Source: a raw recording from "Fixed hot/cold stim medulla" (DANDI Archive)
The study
The authors image the medulla (hindbrain) of live larval zebrafish by two-photon microscopy while the water flowing past is warmed and cooled, to ask how its neurons represent hot and cold.

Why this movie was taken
It is one of many planes recorded one after another, each during its own run of the same roughly 18 min sequence; it was not chosen for what it shows. Fish 62, 5 days old, nac -/-; Elavl3-H2B:GCaMP6s; plane index 17. The indicator sits in neuronal nuclei: each small spot is a nucleus, brighter when its neuron is active. One grey panel, 0-1068 s, 171 frames, each a 6.3 s average (15 raw frames), so faster changes are blurred. Pixels 0.893 µm; 1.3 px smoothing; fixed contrast, gamma 0.75; no motion or bleaching correction. Speckle is photon noise; focus may drift; the field may include neighbouring regions, and orientation is unsure. Approximate temperatures (°C): 24.5 until 41 s; 20.4 by 85 s; 23.8 by 115 s; 27.9 by 170 s; 31.0 by 227 s, held to 314 s; 20.2 by 429 s; 19.0 by 505 s; 23.9 by 558 s; 25.2 by 635 s; 29.9 by 673 s, near 30.4 to 742 s; 25.7 by 821 s; 24.2 by 881 s; 19.8 by 939 s; near 19 to 985 s; 26.2 by 1019 s; 26.8 at end.

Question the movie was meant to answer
Does nuclear fluorescence in this plane change with water temperature, and if so where and when?

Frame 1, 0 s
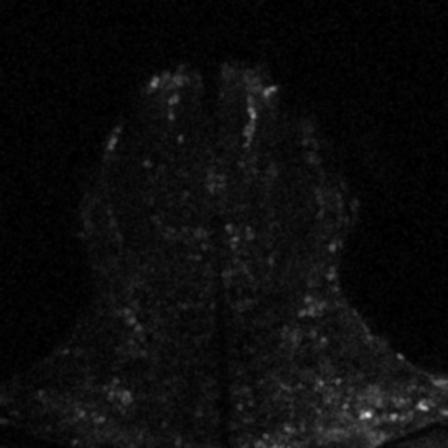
Neurons of the larval medulla lie here in two halves on either side of a dark midline, which is probably largely neuropil, fibres or ventricle with few labelled nuclei. From other work in larval zebrafish, trigeminal endings in the skin of the head sense heating and cooling and carry that information into the hindbrain, where medullary neurons process it and can pass it to circuits that control swimming. When a neuron fires, calcium enters the soma and spreads into the nucleus, where H2B-bound GCaMP6s brightens; the nuclear signal rises and decays over seconds, so it reports sustained activity better than single spikes. The coming temperature swings can separate cells that follow warmth, cold or the direction of change, and repeats can separate them from spontaneously active cells.

At the 24.5 °C baseline, most neurons are dim, consistent with low nuclear calcium. Scattered brighter nuclei sit near the midline, along the lateral edges and most densely in the broad end of the tissue, more on one side, perhaps because the plane is tilted. Elongated bright strips at the narrow end could be packed nuclei or non-neuronal fluorescence. One frame cannot distinguish tonic firing from high indicator expression, so these cells are only a reference.

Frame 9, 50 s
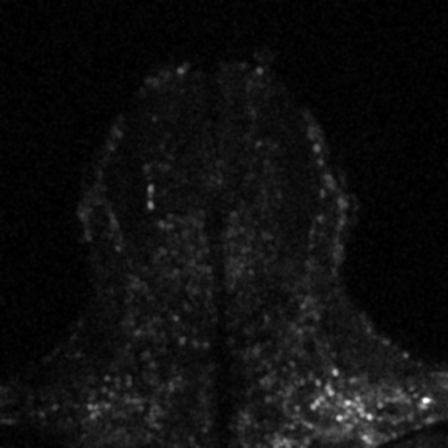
The first cooling has just begun, probably about 1 °C below baseline, and neurons in the broad end look more active: nuclei on the brighter side form a dense, bright cluster, those on the other side brighten less, and neurons flanking the midline show a fainter, widespread rise. The clearest step comes between 44 and 50 s, soon after cooling starts at 41 s, so cold input from the skin of the head could be recruiting them. Arousal or an attempted swim could drive the same rise.

The plane is also moving through the tissue. Before cooling, the strips at the narrow end faded, the lateral margins emerged and new nuclei resolved in the broad end. At 50 s, a bright pair appears beside the midline region and the lateral outlines sharpen, so part of the late brightening is probably different cells entering focus. The baseline cells noted earlier are therefore not a stable reference; a cold response needs repeating at the later coolings.

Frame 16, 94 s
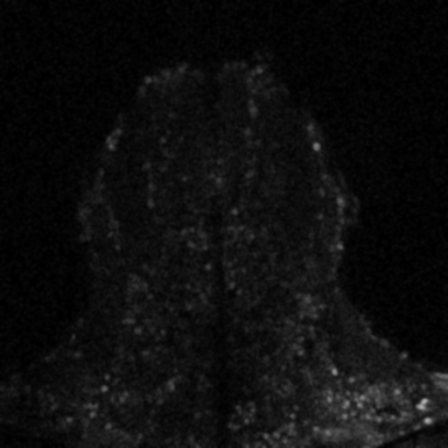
Neurons in the dense cluster stay recruited through most of the cooling. From 57 to 81 s the cluster holds roughly 40 to 50% above its level at the start of the recording, with a second maximum near 75 s as the water approaches 21 °C. It loses most of that gain by 94 s, just after rewarming starts at 85 s, although the water is still near 21 °C. The broad end's other half follows the same course more weakly. This fits neurons driven by cold or falling temperature and released when the water starts to warm, rather than a brief onset response that adapts. Cells beside the midline behave differently: their rise at 50 s is gone by 57 s and returns partly at 75 s, which looks more like arousal or swim-related activity.

One cluster nucleus brightens by 57 s, peaks near 63 to 69 s and fades by 88 s, but it was also bright at 37 s, before cooling, so it may simply fire intermittently.

Focus remains an alternative for part of this. The bright pair fades by 63 s and returns at 75 s with sharper lateral outlines, when the midline rise also returns, so small movements accompany some of the brightening.

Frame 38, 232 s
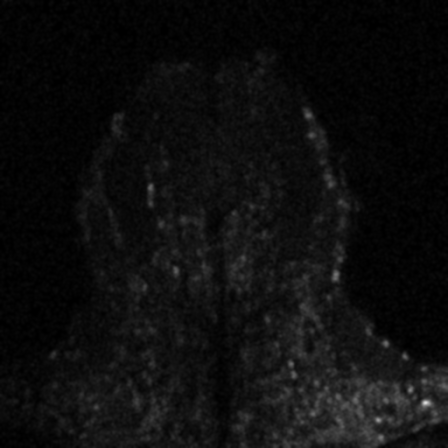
Most neurons in this plane do not follow the warming step by step. As the water climbs from about 21 to 28 °C by 170 s, the tissue beside the midline stays dim. In the dense cluster, different single nuclei brighten in turn, one near 119 s, another near 138 s and a few by 188 to 207 s, which looks more like scattered activity or changing focus than shared warmth coding.

The clearer change comes late. Neurons on both sides of the midline, near its forked dark zone, brighten together by about a third in one step at 226 s, just as the water reaches 31 °C, and stay raised at 232 s. A bilateral rise would fit recruitment by strong heat, or of circuits for heat-evoked swimming. At 226 s most nuclei are still fairly sharp; by 232 s many look stretched along the body axis, the cluster's nuclei blur together and the narrow end has dimmed, so the fish probably moved. Neural activity leading into a movement is therefore possible, although a shift of the plane could add to the rise. It must persist through the hold at 31 °C, and recur at the second heating, to count as a heat response.

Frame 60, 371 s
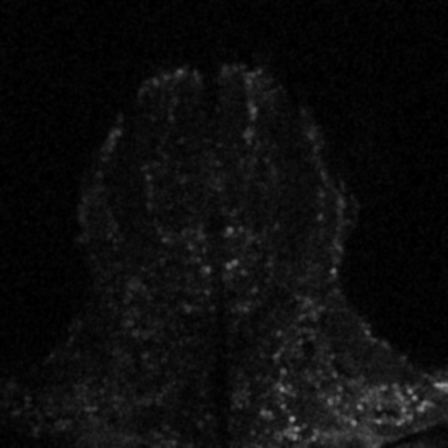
Two sets of neurons now separate around the switch from heat to cooling. During the hold at 31 °C, small groups of nuclei on both sides of the midline, toward the narrow end, are bright from 258 to 302 s, as is one nucleus beside a round dark gap in the brighter half. They begin to fade by about 327 s, soon after cooling starts at 314 s, and are largely gone by 351 s. That timing suits sustained heat-driven firing that is released as heat input falls.

As the water drops toward about 26 °C, different nuclei brighten close to the midline on both sides and at the inner edge of the cluster in the brighter broad end, clearly by 339 s. They could be responding to falling temperature, since absolute temperature is still above baseline.

The population beside the midline behaves differently again. Its rise at 226 to 232 s recurs as short bilateral pulses at 251, 270 and 282 s, several with nuclei stretched along the body axis, and once more at 320 s. Repeated swim attempts during heat would produce such pulses, with or without a shift of the plane. Tissue movement still competes with the other readings too, because the narrow-end strips return by 371 s as the water cools.

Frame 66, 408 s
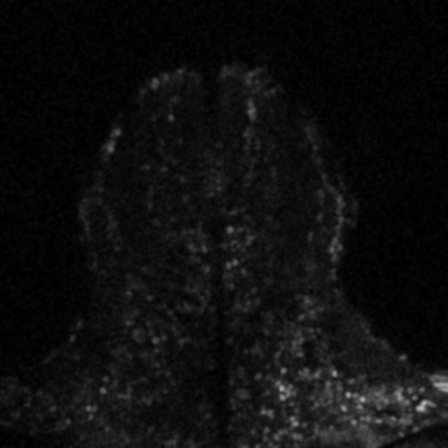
Neurons in the broad end and beside the midline are recruited again as the water cools through roughly 24 to 23 °C. They change little until 390 s, then brighten by 396 to 402 s on both sides and stay raised at 408 s, near 22 °C. The rise is strongest in the dense cluster on the brighter side, where one nucleus at the cluster's inner edge emerges at about 390 s and persists.

This partly repeats the rise near 50 s, at a similar temperature. Since cooling began at 314 s, the delay argues against a simple cooling-onset response and suggests recruitment once the water falls to about baseline or below. Arousal or swim-related activity remains possible.

Not all midline cells join: several nuclei bright at 371 s have dimmed, so the earlier falling-temperature group is not uniform. The lateral outlines also change again, with a loop emerging on the dimmer side, so temperature-linked tissue movement could mimic this repeat. Whether the rise lasts through the cold hold will be informative.

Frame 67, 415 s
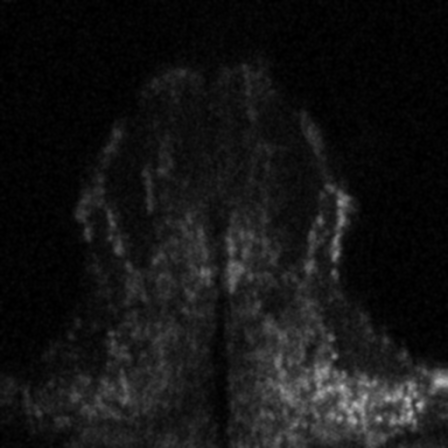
The fish most likely made a swim or struggle attempt as the water neared 21 to 22 °C. Within a single average, nuclei that were separate points at 408 s smear along the body axis on both sides. The tissue also changes depth: nuclei at the narrow end fade, while paired lateral outlines and a thin strip inside the dimmer side emerge.

Tissue beside the midline and across the broad end brightens on both sides, most in the dense cluster. Smearing alone would spread light rather than add much, so either brighter layers were swept through the plane or neurons fired broadly, as swim circuits and feedback from movement could make them do. This frame cannot separate the two.

The bilateral rise at 232 s, also with stretched nuclei, now looks more movement-linked than heat-specific, since a similar one occurs here in the cold. The rise from 396 s preceded this smear, so it could reflect cold drive or arousal building toward movement.

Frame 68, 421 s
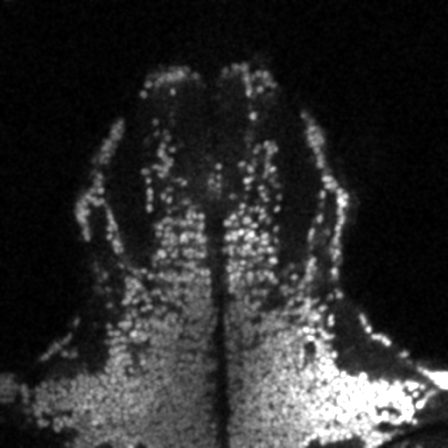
Nearly every neuron in this plane now seems loaded with calcium at once, far beyond the scattered responses seen so far. Within one average, as the water nears 20.5 °C, nuclei beside the midline and packed across the broad end brighten several-fold on both sides, filling areas that were almost dark; the dense cluster saturates the display.

The nuclei are round and sharp again, so the tissue has steadied, and the lateral outlines and thin inner strip stay where they were at 415 s. Those outlines brighten less than the central tissue, which argues against a simple gain change. Some shift in depth is still likely, since narrow-end nuclei and the dark gap in the brighter half have returned.

Such unselective recruitment does not look like cold coding. It could be a seizure-like discharge or spreading depolarization, perhaps promoted by the cooling, or an intense struggle. The smear at 415 s may have been its onset rather than an ordinary swim. How long it lasts should help distinguish these.

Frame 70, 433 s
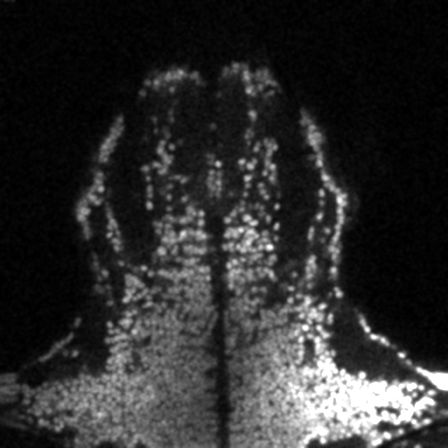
The hindbrain neurons stay heavily loaded with calcium as the water reaches about 20 °C, at least 12 s after the jump. Nuclei on both sides of the midline and across the broad end remain bright, with only slight dimming in the densely packed medial tissue and around the dark gap. A single brief burst should leave a clearly falling GCaMP6s signal by now, so calcium is probably still entering, being cleared slowly, or near the indicator's ceiling. That makes a short struggle less likely and favours a prolonged discharge or depolarization. No travelling front is visible, although 6.3 s averages could hide one; the dense cluster is saturated, so its own decline would also be hidden.

The tissue has not fully settled: paired nuclear columns at the midline resolve while other nuclei blur slightly and the lateral outlines shift. A lasting change of depth could therefore also sustain some of the brightness, so the earlier "nearly every neuron" wording was too firm.

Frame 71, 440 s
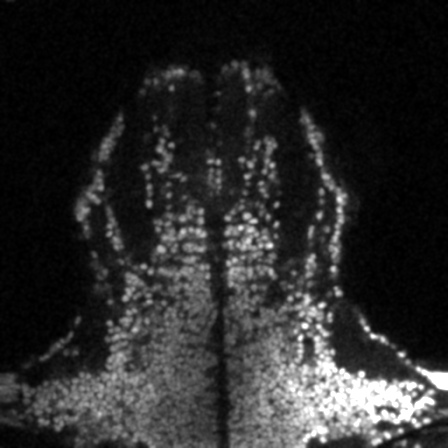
The hindbrain neurons are probably starting to clear their calcium load, slowly and on both sides together, while the water stays near 20 °C. The packed nuclei beside the midline and across the unsaturated broad end still hold about 80 to 90% of their peak rise, and the dense cluster loosens at its margins, where single nuclei separate within what had been saturated signal. No front crosses this tissue, so its fade looks like shared recovery. Because the water is not rewarming, it also argues against these cells simply tracking absolute cold.

Two groups depart from this. Nuclei at the narrow end have already lost about half of their rise, on both sides. They may have stopped firing sooner, or the tissue there may have tilted out of the plane, as it did earlier. In contrast, one nucleus on the midline between the paired columns doubles in brightness between 433 and 440 s while its neighbours dim, which suggests a cell that joins late.

About 19 s after the jump, most of the signal remains, which still fits a prolonged discharge or depolarization, helped by slow decay of nuclear GCaMP6s. Most nuclei stay sharp and in place, in transverse rows split by dark bands, possibly crossing fibres.

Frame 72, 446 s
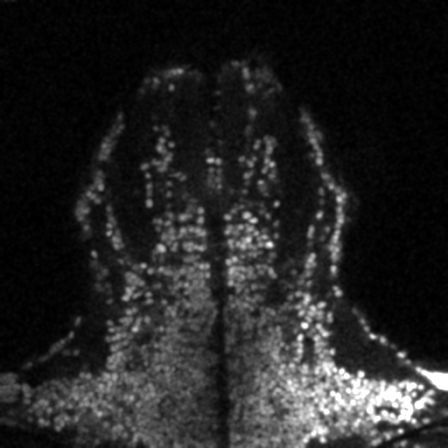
The hindbrain neurons keep clearing their calcium load while the water stays near 20 °C, and the decline now reaches the dense cluster. Its inner part falls below the display ceiling, so single bright nuclei stand out among dimmer neighbours, while its outer part stays saturated. The medial tissue and the other side dim too. The cluster's larger visible drop need not mean faster recovery, since saturation hid its earlier decline.

Most landmarks hold their places, including the dark gap, the nuclei around it and the lateral outlines, so falling calcium explains this step better than a large change of depth. The nuclei of the lateral outlines fade in step with the medial ones, as expected if they took part in the same discharge. Those at the narrow end are well ahead and may also be drifting out of the plane.

Recovery is uneven from cell to cell: one nucleus next to the dark gap and several along the cluster's edge stay bright. They may still be firing, clear calcium more slowly or carry more indicator. The midline nucleus between the columns is still brightening, so at least some activity continues. About 25 s after the jump, the shared fade without a general renewed rise suggests the discharge is ending rather than being sustained by cold.

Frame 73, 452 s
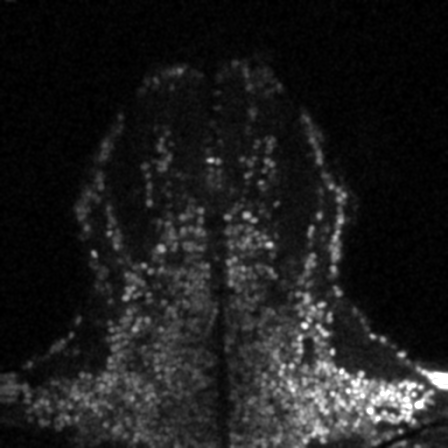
The hindbrain neurons clear calcium on both sides together, about 31 s after the jump, while the water stays just below 20 °C. This is the steepest part of the decline: medial tissue falls from about two thirds to two fifths of its peak rise in one step. A slow start followed by a faster fall fits an indicator near its ceiling, a discharge that has now stopped, or both. Most of the cluster is below the display ceiling, so its decline can be seen more directly. Landmarks around the dark gap and along the midline hold their positions, and the lateral outlines fall in step with them, which favours falling calcium over a large shift of depth.

A few cells go against this trend. One of the paired midline nuclei toward the narrow end has tripled in brightness since 433 s, and a nucleus on the dimmer side's lateral margin, hardly brighter at 421 s than before, has risen steadily as the others cleared. Slow clearance or high indicator content cannot produce a rise, so these cells were probably activated late, perhaps by rebound as the discharge ended, or perhaps by cold; entry into the plane is less likely while neighbours stay put. The nuclei above the dark gap and at the outer end of a medial row merely stay bright, so slow clearance could explain them.

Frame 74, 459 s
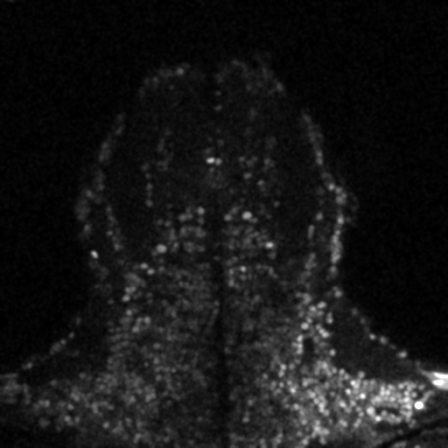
The hindbrain neurons are still clearing calcium about 38 s after the jump, although the water is still cooling slightly below 20 °C. The medial tissue and both broad-end halves dim again, and the dense cluster has opened into separate nuclei of graded brightness. The paired columns toward the narrow end fade strongly, yet the bright pair on the midline between them keeps its brightness and position. That contrast, with the dark gap and lateral outlines also in place, favours calcium recovery over a large shift of depth, though a slight tilt or drift remains possible.

The nucleus above the dark gap now dims with its neighbours, so its earlier persistence probably reflected slow clearance or high indicator content rather than renewed firing. The midline pair, the nucleus on the dimmer side's lateral margin, a few nuclei in the medial rows on both sides and one at the cluster's outer tip stand out more as the rest fades. The first two were dim before the discharge and kept brightening during it, so high resting fluorescence is unlikely; late firing, with or without cold drive, fits better. The outer-tip nucleus was already bright before the discharge, so for it high indicator content remains a good explanation.

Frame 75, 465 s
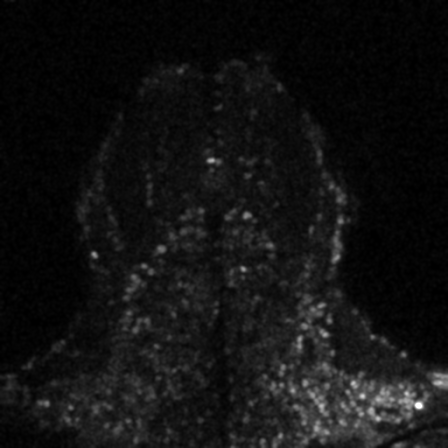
The hindbrain neurons have now lost about nine tenths of their shared calcium rise, about 44 s after the jump, while the water cools to roughly 19.6 °C. Medial tissue dims on both sides until its packed transverse rows break into scattered nuclei, and the dense cluster dims too but remains the brightest population. Recovery during continued cooling further weakens absolute cold as what sustained the discharge.

The lateral outlines and the bright structure at the tissue edge fade on nearly the same course. Since they had brightened several-fold in the discharge, their fading is expected from calcium clearance. A small movement is still likely, because the narrow end has dropped below its level before the discharge and several nuclei near the dark gap look stretched obliquely.

The set of persistent cells is thinning: one midline-pair member and several medial-row nuclei dim, while the other pair member and the nucleus at the cluster's outer tip persist. The nucleus on the dimmer side's lateral margin is past its peak but still bright. At the far lateral end of that side, a close pair of nuclei that lit with the discharge now stands out because its neighbours have cleared.

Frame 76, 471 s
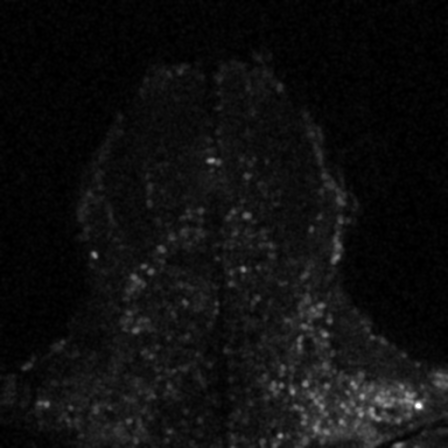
The hindbrain neurons are near the end of their shared recovery, about 50 s after the jump, with the water still cooling to roughly 19.5 °C. Medial tissue on both sides and the dense cluster dim a little more, in smaller steps than before, and only a few percent of the peak rise is left, as expected when nuclear calcium approaches rest. No renewed rise accompanies the deeper cold.

A change of depth may add to this step. The flank outline on the brighter side softens and a faint loop appears beside the lateral margin, yet nuclei around the dark gap largely keep their positions.

Against this fading, the cluster's outer-tip nucleus and the close pair at the far lateral end of the dimmer side change little, while the brighter midline-pair member loses about a fifth of its signal but still stands out. The far-lateral pair was dim before the discharge, so high indicator content alone does not explain its persistence; continued firing in the cold, or slow clearance, could.

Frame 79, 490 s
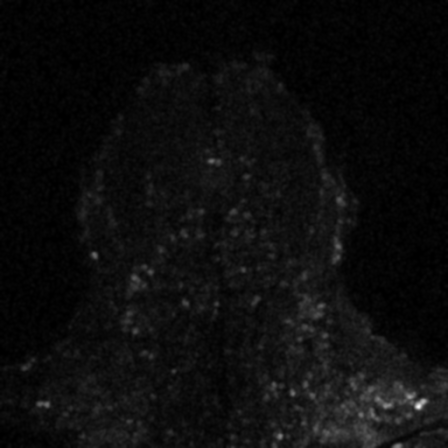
The hindbrain neurons have finished their shared recovery by about 69 s after the jump, with the water near 19.2 °C: medial tissue and the dense cluster are back at, or slightly below, their level of the minutes before the discharge. The last dimming is gradual. Packed medial nuclei on both sides become harder to separate, and the cluster thins to a few bright nuclei over a hazy background. Loss of focus may contribute, because the dark gap blurs by 490 s, its surrounding nuclei fade and the flank beside it becomes more diffusely bright.

Deeper cold does not re-excite the population, even though the cluster had brightened before the discharge in milder cold. Neurons left less excitable by the discharge would behave this way. The brighter midline-pair member keeps weakening, as does the nucleus on the dimmer side's lateral margin, which fits late discharge firing that is now clearing; the far-lateral pair dims only slightly and remains a candidate for cold-sustained firing. At the cluster's outer tip, the single bright nucleus becomes a close pair at 490 s. A neighbour may have started firing, but a small movement that splits one nucleus or brings another into focus could look the same.

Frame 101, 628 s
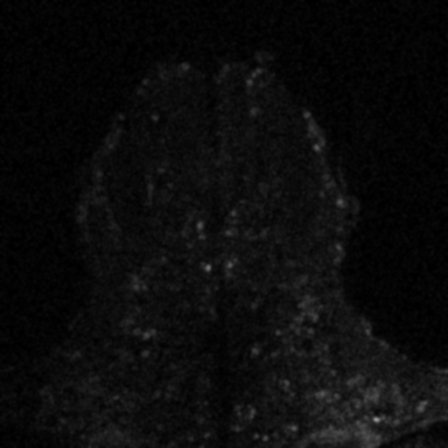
As the water rewarms from about 19 to 25 °C, the hindbrain neurons settle below the brightness they had before the discharge. By about 600 s the dense cluster is roughly 30% and the medial tissue and other half up to about a quarter dimmer than in the minutes before it, while the lateral outlines have only returned to their earlier level. Reduced spontaneous firing after the discharge would explain this; in larval zebrafish, induced seizures are followed by reduced neural activity and sensory responses (PMC13550772). Drift or bleaching could contribute.

The cells left bright in the cold now separate. The midline pair is nearly lost by 515 s, when warming has barely begun, so it follows the discharge rather than the cold. The outer-tip nuclei fade between about 510 and 560 s. The far-lateral pair on the dimmer side holds to about 552 s, then fades out by about 600 s as the water passes 24 °C, as release from cold predicts.

Other nuclei brighten during rewarming. Two at the cluster's lower margin become among the brightest in the plane, peaking near 580 to 600 s, and one medial to the dark gap peaks near 559 s and fades by 603 s; all could signal rising temperature or fire intermittently. A near-symmetric pair flanking the midline is clear by 584 s and dims slightly by 628 s.

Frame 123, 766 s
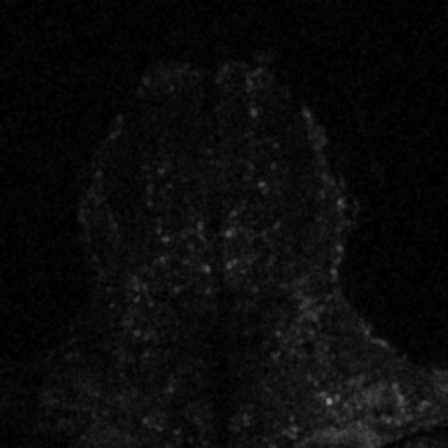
The second heating does not recruit this population as a whole. As the water climbs from about 25 to 30 °C, the medial neurons dim, and they recover only slightly once it is held near 30 °C. The bilateral pulses of the first heating do not recur. They may have been movement-linked, but the neurons may also still be less excitable after the discharge, since the dense cluster reaches its lowest level of the recording here. The pair flanking the midline weakens by 653 s and is nearly lost by 672 s, so it does not simply follow warmth.

Small nuclei on both sides of the midline emerge gradually from 697 to 741 s and remain at 766 s. A few lie in the columns toward the narrow end and partly repeat the first hold, but fewer and dimmer. The others lie close to the midline and include the flanking pair, which returns while the temperature is steady. Slow recruitment by sustained heat is possible. They have not yet faded about 24 s into cooling, near 29 °C, so release from heat is unproven, and drift could also bring them into focus.

Within the cluster, an outer nucleus is bright only at 653 to 672 s, during warming, and an inner one peaks at 697 s and again at 766 s, which suggests intermittent firing rather than temperature tracking.

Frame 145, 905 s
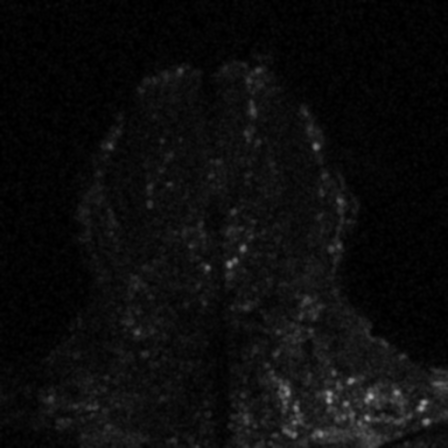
Neurons in the dense cluster on the brighter side are recruited again as the water cools, in two stages. A few nuclei at the cluster's inner edge brighten by 785 to 810 s, while the water falls from about 28 to 26 °C, and the cluster as a whole recovers slowly from its low. Then, between 879 and 885 s, the cluster jumps by about a sixth, just as cooling resumes at 881 s and the water drops below 24 °C; many nuclei, with the inner-edge group strengthening, stay bright to 905 s. No shift of the plane or smear marks this step, and the other half and the tissue beside the midline do not jump with it, so cold-linked firing explains it better than movement. The earlier coolings recruited the cluster near the same temperature. The other half shows only a few weak lateral nuclei, and no population-wide discharge accompanies the rise.

The cells of the heat hold now split. Several small nuclei toward the narrow end fade by 836 s, as release from heat predicts. The pair flanking the midline brightens to 810 s, with a second nucleus beside one member, and all persist through 905 s, so heat does not explain them. Cells medial to the dark gap brighten near 810 s, fade, then partly return near 880 s, suggesting intermittent firing.

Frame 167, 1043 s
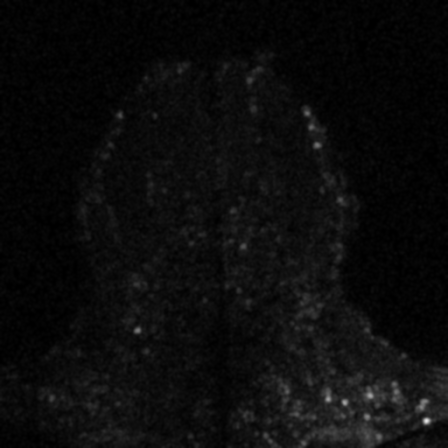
Cold-linked recruitment builds, wanes partly during the cold and ends when rewarming starts. As the water falls to about 20 °C, neurons in the dense cluster, especially along its inner edge, brighten further to 930 to 936 s, with weaker rises beside the midline and around the dark gap on both sides. Near 19 °C the response sags, but at 974 s the cluster still holds more than half of its gain. It then drops within about 12 s of the start of rewarming at 985 s, and the inner-edge group is lost by 992 s while the water is still near 21 °C. Partial adaptation combined with release on warming fits this better than either steady coding of absolute cold or adaptation alone.

The pair flanking the midline weakens over the same period and disappears by 999 s. That step includes a depth change, because the dark gap blurs and the flank outline alters, so release from cold cannot be fully isolated.

Some cluster nuclei regain brightness from 1011 to 1018 s, near 26 °C, and several remain at 1043 s. The outer-tip cells also stay visible, so their earlier loss on rewarming does not clearly repeat. On the dimmer side, one lateral nucleus stands out from 999 s onward: possibly warming-driven, but a shift into focus is equally plausible.

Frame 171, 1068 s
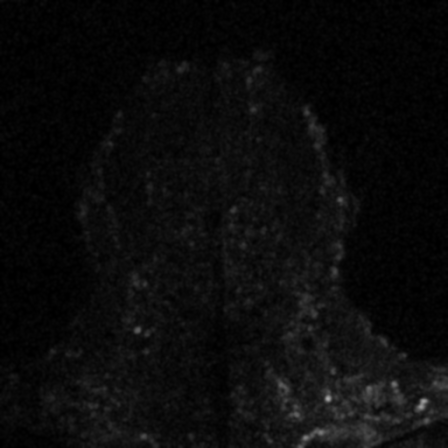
Most hindbrain neurons end the recording at low nuclear calcium, while the water warms only slightly to about 26.8 °C. Within the dense cluster, neighbouring nuclei diverge: two dim in turn, one mostly by 1049 s and the other by 1062 to 1068 s, while a more medial one stays bright. At the outer tip, one nucleus fades by 1055 s as its neighbour peaks, then dims slightly. With temperature almost steady, this looks more like intermittent firing or small shifts of focus than a shared thermal response. Focus is clearly changing, because the dark gap sharpens again and arcs at the tissue edge emerge by 1068 s.

The lateral nucleus on the dimmer side persists, so warming drive remains possible but was never tested by recooling.

Overall, recruitment of the dense cluster near or below baseline temperature, seen in all three coolings, is the best-supported thermal response here, although movement of the plane leaves it provisional. Sustained-heat responses are weaker candidates, and the discharge at 421 s occurred in only one of the three coolings.

